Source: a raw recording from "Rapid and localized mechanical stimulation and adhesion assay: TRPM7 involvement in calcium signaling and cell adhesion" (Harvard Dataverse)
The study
The authors vibrate the gel beside human umbilical vein endothelial cells (HUVECs) with a glass probe and follow intracellular calcium. One series varies the gel coating; the other compares siRNA against the ion channel TRPM7 with non-targeting siRNA.

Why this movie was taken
It is one of many recordings in the siRNA series, made to compare calcium between conditions; it was not selected for what it shows. The cells received TRPM7 siRNA 2 days earlier (from the file name) and sit on fibronectin-coated 20 kPa polyacrylamide at 37 °C. Left: DIC. Right: same field, YPet/ECFP ratio of the Cameleon FRET sensor (higher = more calcium), log scale: blue ≤1.5, cyan 2.0, green 2.7, yellow 3.7, red ≥5. Brightness follows sensor fluorescence; colour in dim areas is unreliable. 40x widefield, about 0.4 µm per pixel (inferred). 31 uneven frames over 0-817 s: 30 s apart at baseline, about 6-12 s after each stimulus, then 30 s again. Stimuli (207 Hz vibration) were logged between frames 6 and 7 (150-242 s) and 21 and 22 (491-616 s); neither is filmed, and probe position is not logged. Ratio channels were smoothed and background-subtracted, without bleach or drift correction.

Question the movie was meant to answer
Does the calcium ratio change after either stimulus, and if so where, when and by how much?

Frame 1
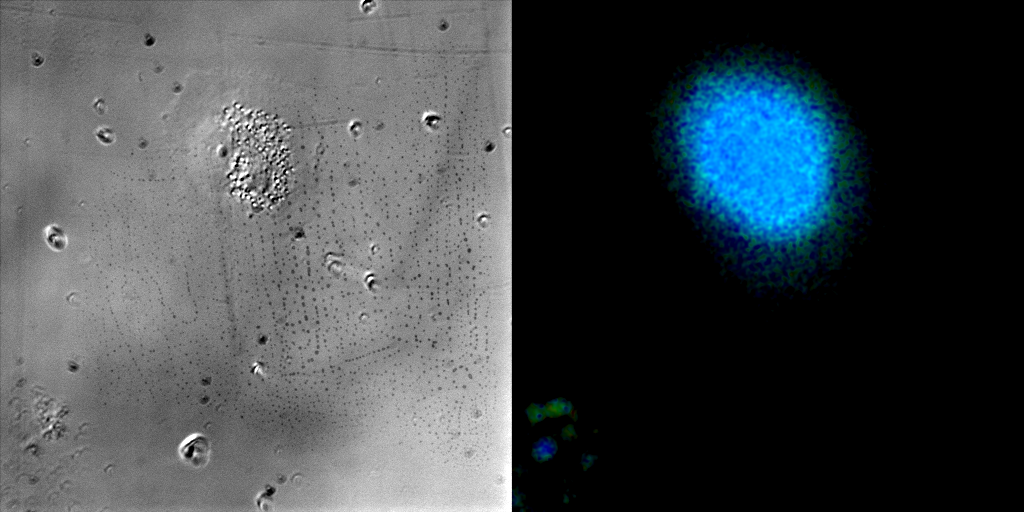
A single endothelial cell sits on fibronectin-coated gel, which it would normally grip through integrins linked to contractile actin. Its cytosolic calcium is kept low by pumps at the plasma membrane and ER, and can rise through entry channels or release from ER stores. When calcium binds the Cameleon's calmodulin, the sensor folds, FRET from ECFP to YPet increases and the ratio climbs. TRPM7 conducts calcium and magnesium and carries a kinase domain; other work describes it as a stretch-activated channel in epithelial cells (PMC8137958). Vibrating the gel will test whether strain at the adhesions still raises calcium after TRPM7 siRNA, though this recording cannot show how much channel remains.

For now the cell looks unstimulated: its ratio averages 1.80, with nearly all of the body between about 1.7 and 1.9 and no hot spot or wave front. This probably represents resting calcium, but the ratio is uncalibrated and widefield blur could hide small local differences. Refractile vesicles or droplets crowd the middle of the cell, and sensor signal extends well beyond them into a thin, flat sheet with a faint margin. A non-targeting-siRNA cell from the same day carries a similar cluster around its nucleus, so the vesicles need not come from losing TRPM7; stress from transfection is possible. A granular remnant at the far corner has only dim, patchy signal, probably from a damaged cell or debris, and cannot serve as a reliable second responder.

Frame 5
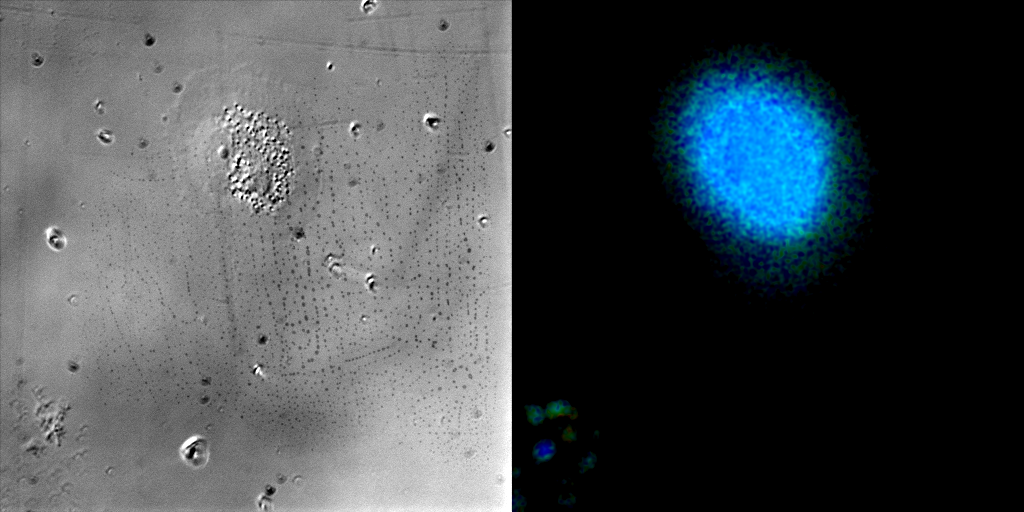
The cell holds its calcium steady through two minutes without stimulation. Averaged over the body, its ratio stays within 1.80 ± 0.01 in every frame, and no patch of raised ratio persists or spreads, so nothing here looks like local calcium release. The side of the cell left of the vesicles reads slightly lower throughout, by about 0.03, which suggests stable structure, perhaps the nucleus or a difference in thickness, rather than signalling. Most likely, calcium leaking in from outside and from the ER is being matched by the pumps. However, sampling every 30 s could miss a brief spike, and an uncalibrated flat ratio would also fit a sensor or cell that responds poorly.

The crowded vesicles keep their arrangement, and the cell shows no clear blebbing, rounding or retraction. This makes rapid deterioration less likely, though it doesn't settle whether the cell is healthy. The steady ratio gives a tight baseline for the first vibration, against which even a rise of a few hundredths would stand out, and says nothing yet about TRPM7's role.

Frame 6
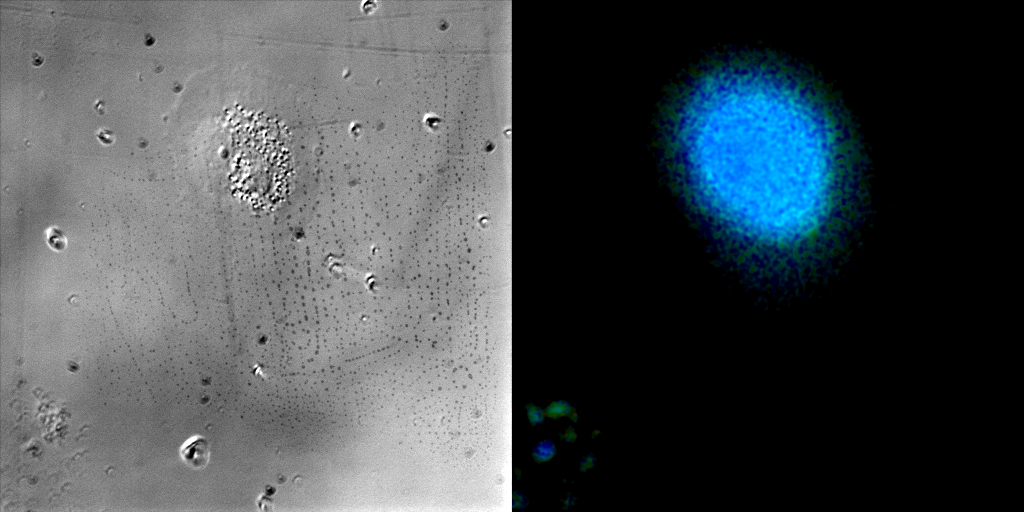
The cell is still holding resting calcium steady, with the body ratio averaging 1.80 and no wave or lasting rise. Entry and leak are probably still balanced by the pumps. A faint high-ratio fleck at the lower rim appears only in this frame, in dim signal, so it's no evidence of calcium entry there. The lower-ratio region left of the vesicle cluster persists, as expected of stable cell structure. The vesicles stay crowded in the same place and the margin doesn't retract, so the cell shows no sign of failing before the stimulus.

This frame, logged at 150 s, closes the baseline before the first vibration. Across the six frames the body average varies by only about 0.004, so a later shift of 0.02 or more over the whole body would exceed the cell's own unstimulated variation.

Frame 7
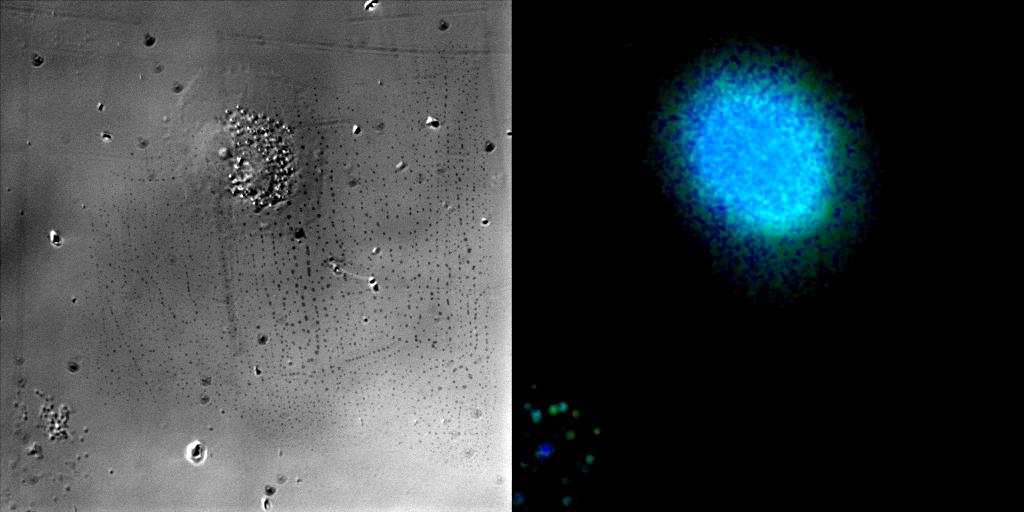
The cell comes out of the first vibration with its calcium raised, most strongly along its lower edge. This frame is logged at 242 s, just after the unfilmed stimulus. The body ratio averages 1.85, up about 0.05 from a baseline that varied by only 0.004, so the change is small but well outside the cell's resting variation. It is graded across the cell: the lower edge rises by roughly 0.11-0.16, the middle by about 0.04-0.05 and the opposite side by only about 0.03. That pattern points to calcium entering or being released near the lower edge, probably the side nearest the probe, though its position isn't logged. In earlier work from this group on vibrated HUVECs, chelating extracellular calcium abolished the response in most cells (PMC3203865), so entry through stretched membrane is the likeliest start.

Focus also shifted across the gap, sharpening the corner remnant's puncta. A focus shift could alter the ratio, but it would not readily produce a rise concentrated at one edge, and the remnant's puncta did not rise with the cell. A larger early peak could already have passed.

The cell remains attached, without clear retraction or blebbing, so the vibration caused no obvious gross damage. A weak response would fit partial TRPM7 loss, but equally a poorly responsive cell or weak local strain.

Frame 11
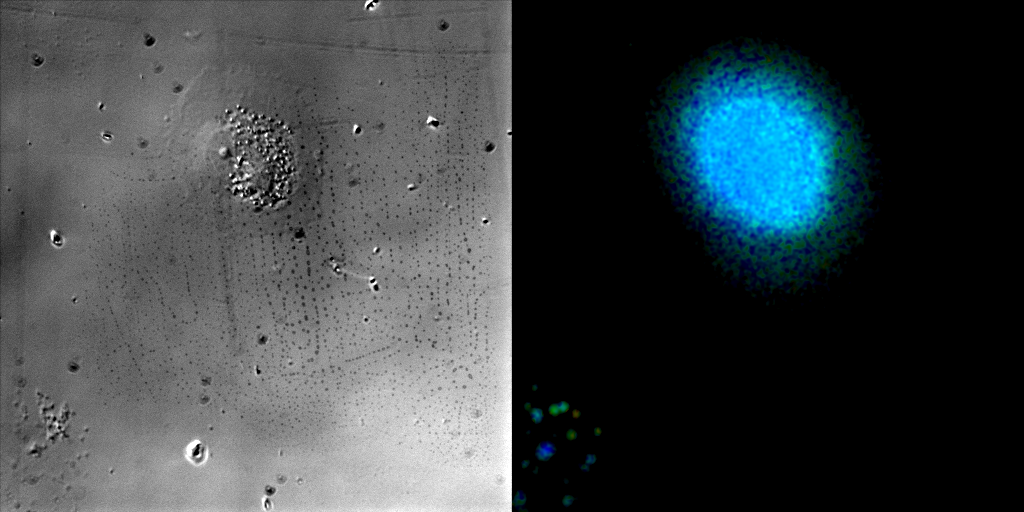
Calcium spreads from the lower edge through the cell, peaks, and starts to fall. At 242 s the lower edge stood far above the rest; by 254 s it has dropped to about 0.09-0.11 over baseline while the opposite side has climbed from about 0.03 to 0.07-0.08, so the rise is nearly even across the cell. The body average reaches its maximum of about 1.87 at 254 s and is down to 1.85 by 274 s. A front crossing the cell in roughly 12 s, flattening as it goes, fits calcium entering at one edge and diffusing through buffered cytoplasm. Release from ER stores may have helped to carry it: in other HUVECs, blocking phospholipase C or the ER calcium pump left responses mostly near the probe (PMC3203865). These frames can't separate the two.

The gel and cell keep the same focus through these frames, so the continued rise and redistribution can't be explained by the focus step across the gap. Sensor brightness falls slightly while the ratio climbs, which also argues against simple recovery from bleaching.

There is no second rise or oscillation. The vesicle-packed cell stays attached without blebbing or retraction, so there is no delayed sign of gross damage. The response is genuine but weak, only about 4% of the resting ratio at its peak, and TRPM7's part remains undecided.

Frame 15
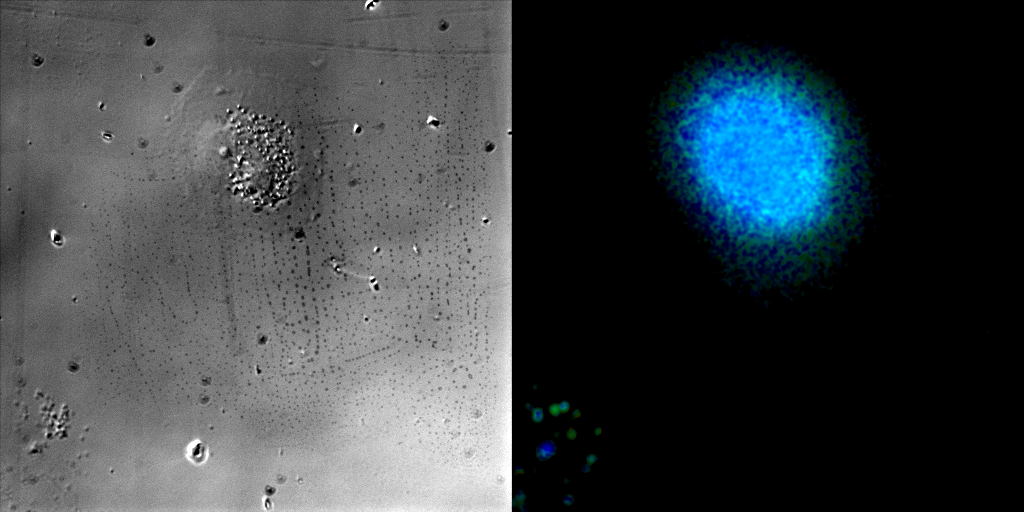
The cell clears its calcium back to the resting level. The body ratio falls from 1.85 at 274 s to 1.82 at 285 s and is back to 1.80 by 301-311 s, so recovery from the 254 s peak takes under a minute, with a time constant near 30 s. Pumps at the plasma membrane and ER, with mitochondria perhaps taking a share, are probably removing calcium faster than it now enters. A smooth return like this suggests the entry or release stopped soon after the vibration.

The focus reached after the stimulus has not changed back, so a focus effect cannot explain why the ratio returns to its earlier value. Bleaching of YPet during closely spaced exposures could contribute a little to the fall, but it would not be expected to follow a rise or to stop at the old baseline.

The usual slight difference between the left side and the lower right remains. The vesicles and the thin margin stay attached without retraction, so the cell shows neither delayed contraction nor calcium overload. TRPM7's part can't be judged from one cell.

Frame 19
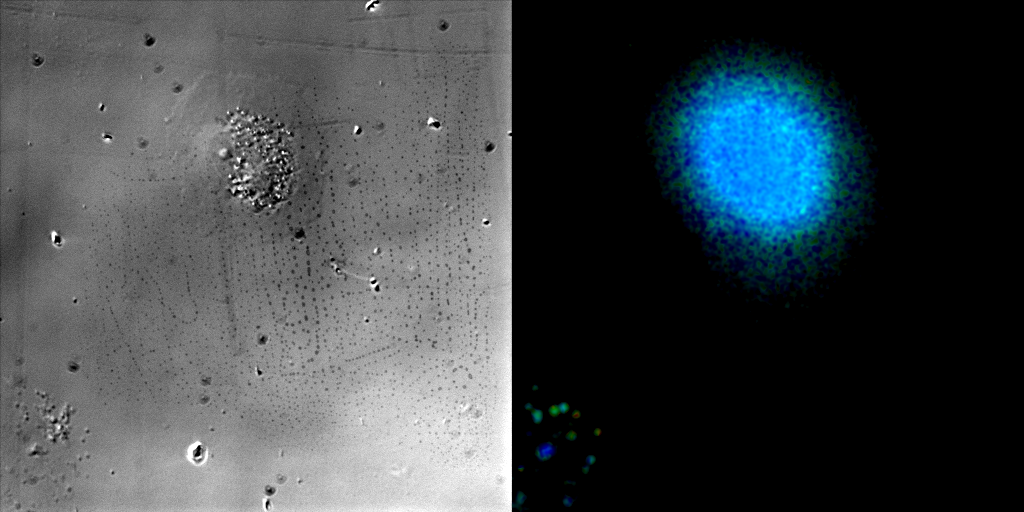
The cell is holding its calcium at resting level, with the body ratio averaging 1.79-1.81 in all these frames and no wave, oscillation or late rise. The recovery is complete, so leak and pumping are probably back in balance at nearly the original set point. Because the ratio stays level under the same focus and continued exposure, progressive bleaching is not moving it noticeably. At 30 s spacing this frame falls at 431 s, still before the second vibration. The interval therefore gives a stable reference for that stimulus, though spikes between frames could be missed.

One short ridge appears at the cell's lower margin at 371 s and has gone by the next frame. It is probably a ruffle or fold in the thin sheet, and it arises with no stimulus and no change in calcium, so this margin seems to be active by itself. The lower-ratio region left of the vesicle cluster keeps its place, although its outline varies with noise. The vesicle cluster shows slight changes that slow vesicle movement could explain; there is no clear retraction or blebbing.

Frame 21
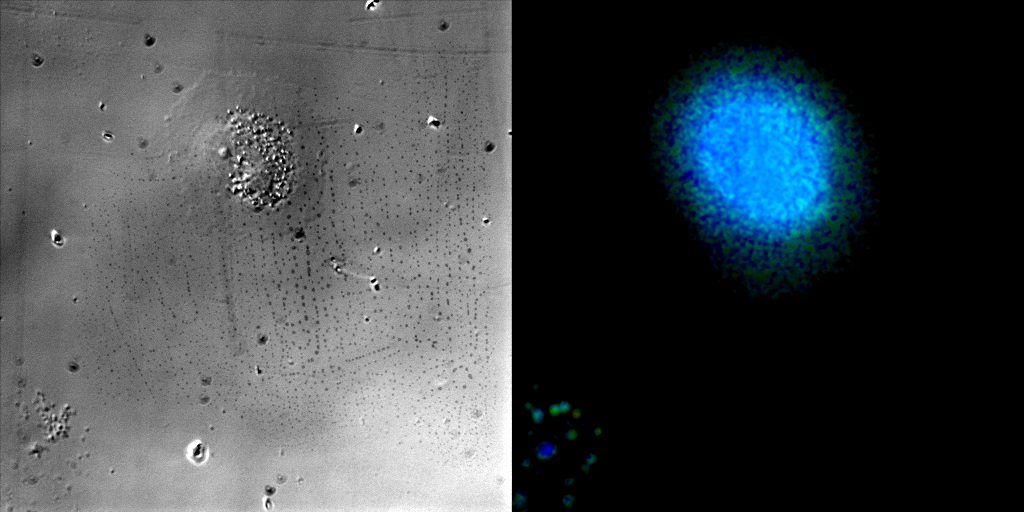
The cell is still keeping its calcium at resting level, with the body ratio averaging 1.80 and no wave, oscillation or sustained rise. Leak into the cytosol and pumping back out are probably still balanced, and nothing of the first response is detectable any longer. The left side stays slightly lower than the right, as it has from the start. Exactly where the lowest patch falls changes between frames, but that is within noise; a smooth, domed part of the cell beside the vesicles lies there, possibly the nucleus, and could account for the lasting difference.

This frame, logged at 491 s, closes the reference period before the second vibration. The cell's thin margin and vesicle cluster stay attached without retraction or blebbing, and only faint ridges show at the lower margin; slight differences among the vesicles could be movement. The cell therefore meets the next stimulus from its original ratio. It has already shown that its sensor can report a small rise and its pumps can clear one, though whether its entry channels and stores have fully recovered is unknown.

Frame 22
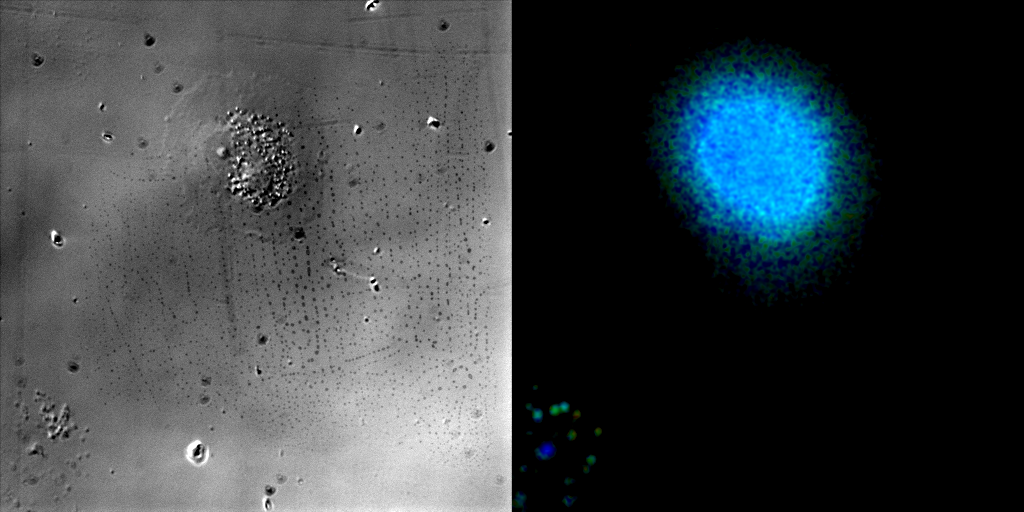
The cell comes through the second vibration without a clear calcium rise. This frame is logged at 616 s, just after the unfilmed stimulus. The body ratio averages 1.81, about 0.015 above the preceding frames, which is a quarter to a third of the first shift and no higher than one unstimulated frame at 401 s. The lower edge is up by about 0.03-0.05, but it too has wandered that far at rest. If calcium entered this time, it was too little to tell from resting variation. Channels or stores may still be refractory from the first response, or the gel under the cell may have been strained less. A spike early in the two-minute gap could also have been cleared, although the first response took the best part of a minute to fade.

A curved ridge about 10 µm long now shows at the cell's lower margin, below the vesicles. The gel marks are as sharp as before, so it is probably a ruffle or fold in the thin sheet rather than an old edge revealed by focus. A similar ridge came and went at 371 s without any stimulus, so it can't be credited to the vibration. The vesicle cluster stays in place without blebbing or clear retraction.

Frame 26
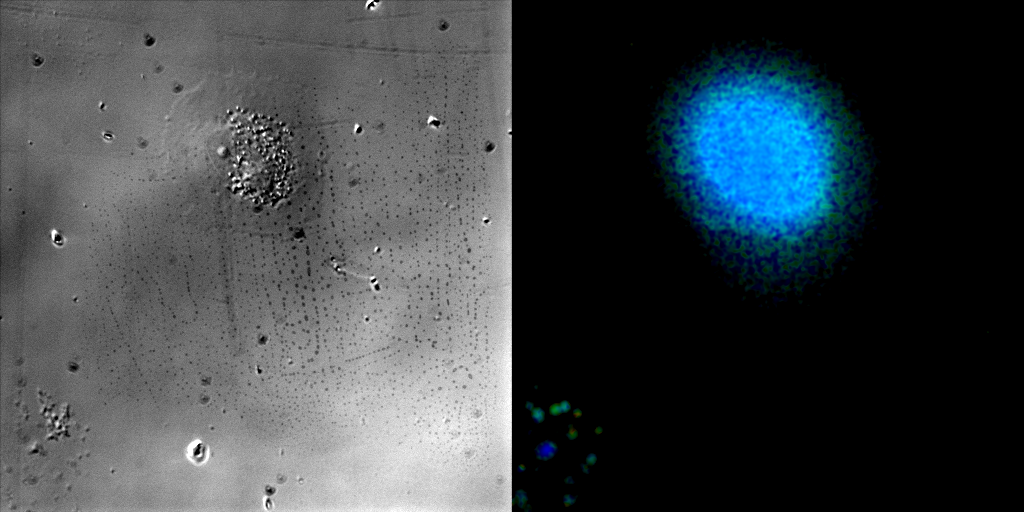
The cell is holding its calcium at resting level, with no delayed wave, oscillation or second rise after the second vibration. From 616 to 637 s, and again at 667 s, the body ratio averages between about 1.79 and 1.81 with no consistent trend, and no part of the cell shows the edge-to-edge spread seen after the first stimulus. Frames this closely spaced did resolve that earlier rise and fall, so a response of similar size beginning at about the end of the gap would have been seen. The left side remains slightly lower than the right.

The ridge at the cell's lower margin sharpens and straightens over the first 20 s or so, then fades by 667 s. A ruffle or fold settling back into the sheet through actin turnover would act on this timescale, and the unchanged focus makes an optical cause less likely. It is not accompanied by a calcium change in the cell body. The vesicles stay in place, and the cell doesn't bleb or clearly retract.

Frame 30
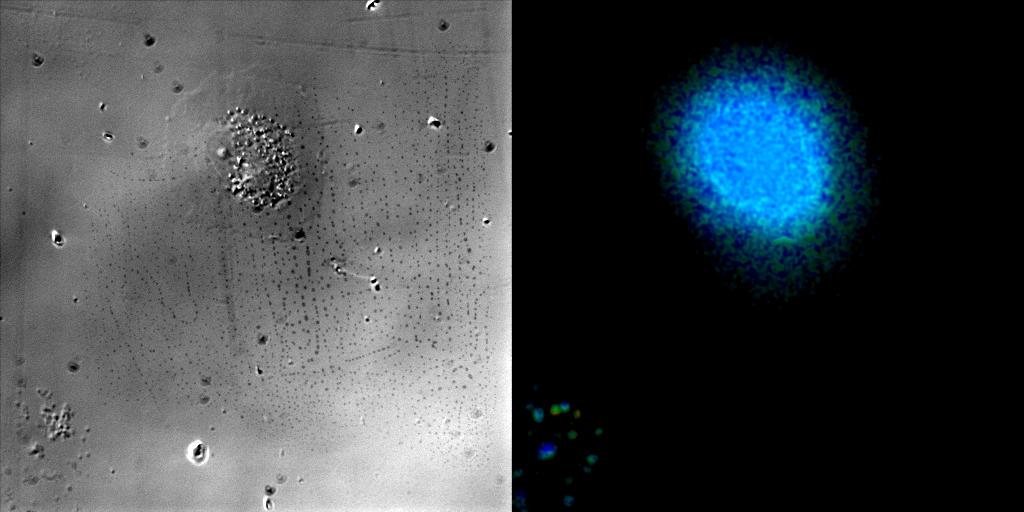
The cell is still holding its calcium at resting level, nearly three minutes after the first frame following the second vibration. The body ratio averages between about 1.78 and 1.80, with the left side marginally lower and no wave, oscillation or lasting rise. Leak and pumping stay in balance, and there is no late response to the stimulus.

A thin, slightly higher-ratio sliver appears at the lower rim only in this last frame. It doesn't spread, and it coincides with a short new ridge at the same place on the cell's margin. A fold in the thin sheet would gather more sensor there, and if it moved between the YPet and ECFP exposures it could shift the ratio, so the sliver isn't evidence of local calcium entry. The margin is again ruffling, or being folded, well after the stimulus.

The vesicle cluster and thin margin stay in place without blebbing or clear retraction, so neither stimulus has visibly triggered delayed contraction or calcium overload. Without a control cell in the field, neither the weak first response nor the missing second one can be attributed to TRPM7 loss.

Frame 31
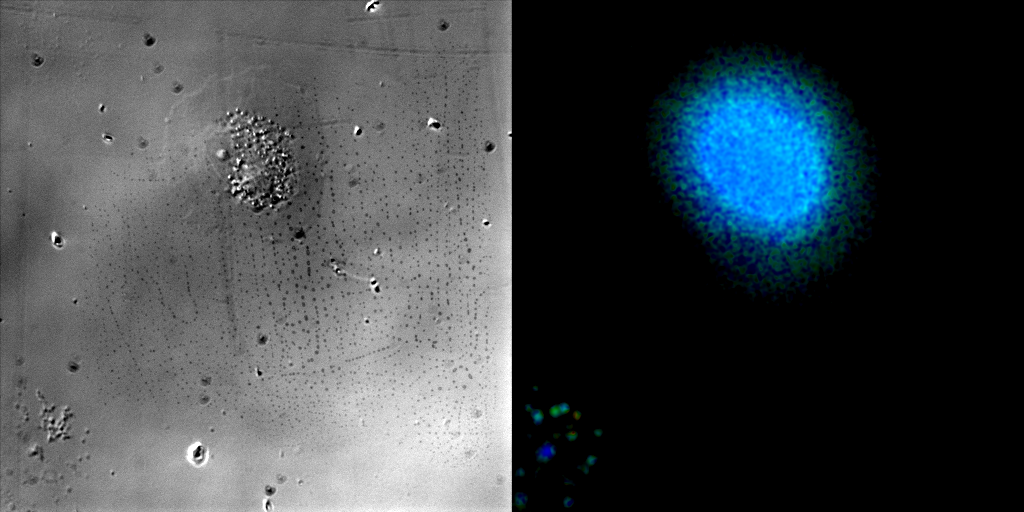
The cell ends the recording with calcium at rest, about 200 s after the first frame following the second vibration. Its body ratio averages 1.79. The lower right stands out less than usual in this one frame, as it briefly did earlier, but the left side is still the lowest, so the standing difference across the cell has not clearly changed.

The high-ratio sliver at the lower rim is gone, and the ridge seen there at 787 s has shrunk to a small spot. Their joint decline favours a transient fold or passing particle over local calcium entry. The vesicle cluster shows no blebbing or retraction.

Across the movie, the cell gave one small calcium response: after the first vibration its ratio rose by about 0.05-0.07 overall and about 0.11-0.16 at the lower edge, spread across the cell in about 12 s and cleared within a minute. The second vibration gave no rise that can be told from resting variation. Larger spikes during the unfilmed gaps remain possible. TRPM7 loss, weak strain, and a poorly responsive or refractory cell all remain plausible explanations for the weakness; comparison with many control-siRNA cells is needed.

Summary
An endothelial cell keeps cytosolic calcium low by balancing entry and store leak against plasma membrane and ER pumps. Cameleon reports that balance: calcium binding increases FRET and the YPet/ECFP ratio. Vibration could strain adhesions and open channels, possibly including TRPM7, or release stored calcium.

Using logged times, this cell held a body-average ratio of 1.80 from 0 to 150 s, varying by about 0.004. At 242 s, after the first vibration, it read 1.85 and was highest at the lower edge. By 254 s calcium had spread almost evenly and the average peaked at 1.87. It then fell with a time constant near 30 s and was back at 1.80 by 301-311 s, as expected if pumps cleared a brief entry. Focus shifted across the gap but stayed put while the ratio rose further, spread and recovered, so it cannot explain the response. After the second vibration, at 616 s, the cell read 1.81, within its resting range, and stayed at 1.78-1.81 to 817 s. The cell stayed attached, without blebbing or clear retraction.

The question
Yes after the first stimulus, not detectably after the second. The first rise was about 0.05 at 242 s (frame 7, labelled 163 s) and 0.07 at 254 s (frame 9, labelled 218 s), or 3-4% of rest. At 242 s it was about 0.11-0.16 at the lower edge against about 0.03 on the opposite side; by 254 s that side had reached 0.07-0.08. Recovery was complete by frame 14 (labelled 354 s, logged 301 s). After the second stimulus (frame 22, labelled 572 s) the average was up only 0.015, no more than in an unstimulated frame. Spikes within either gap could be missed.

The first rise is weak: earlier work from this group on vibrated HUVECs counted changes within 10% as no response (PMC3203865). On the same day, a non-targeting cell rose from 2.03 to 2.33 and another TRPM7-siRNA cell from 1.75 to 2.11 in their first frames after stimulation, both strongest at the lower edge. Since a cell given the same siRNA responded far more, knockdown alone doesn't explain the weakness here. Weak strain, incomplete or variable knockdown, and a poorly responsive cell all fit.

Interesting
The first response starts at one edge and evens out across the cell in about 12 s. This could be entry near the probe followed by diffusion, or entry amplified by ER release; in other HUVECs, blocking phospholipase C or the ER pump kept responses mostly local (PMC3203865). Confidence in the spread is good, in its mechanism low. Repeating it with thapsigargin, and filming through the vibration with the probe logged, would decide.

Short ridges come and go at the lower margin: at 371 s without a stimulus, at 616-637 s, and at 787 s, when a sliver of altered ratio coincides. They are probably membrane ruffles or folds, and since they also arise without vibration they need not be caused by it. Labelled actin would test this.

The cell carries a persistent cluster of refractile vesicles within a broader, flatter area of sensor signal. They could be lipid droplets, swollen endosomes or lysosomes. A same-day non-targeting cell has a similar cluster, and HUVECs stably silenced for TRPM7 keep normal total magnesium (PMC10052067), so TRPM7 loss is not needed to explain it. BODIPY and LysoTracker staining would identify the vesicles.

The corner remnant's two clearest puncta keep very different apparent ratios throughout, about 1.6 and 2.7, and don't follow the cell's rise. They could hold trapped sensor at different calcium or pH, or be autofluorescent. Confidence is low because the signal is dim. Separate-channel images and sensor-free cells would distinguish these.

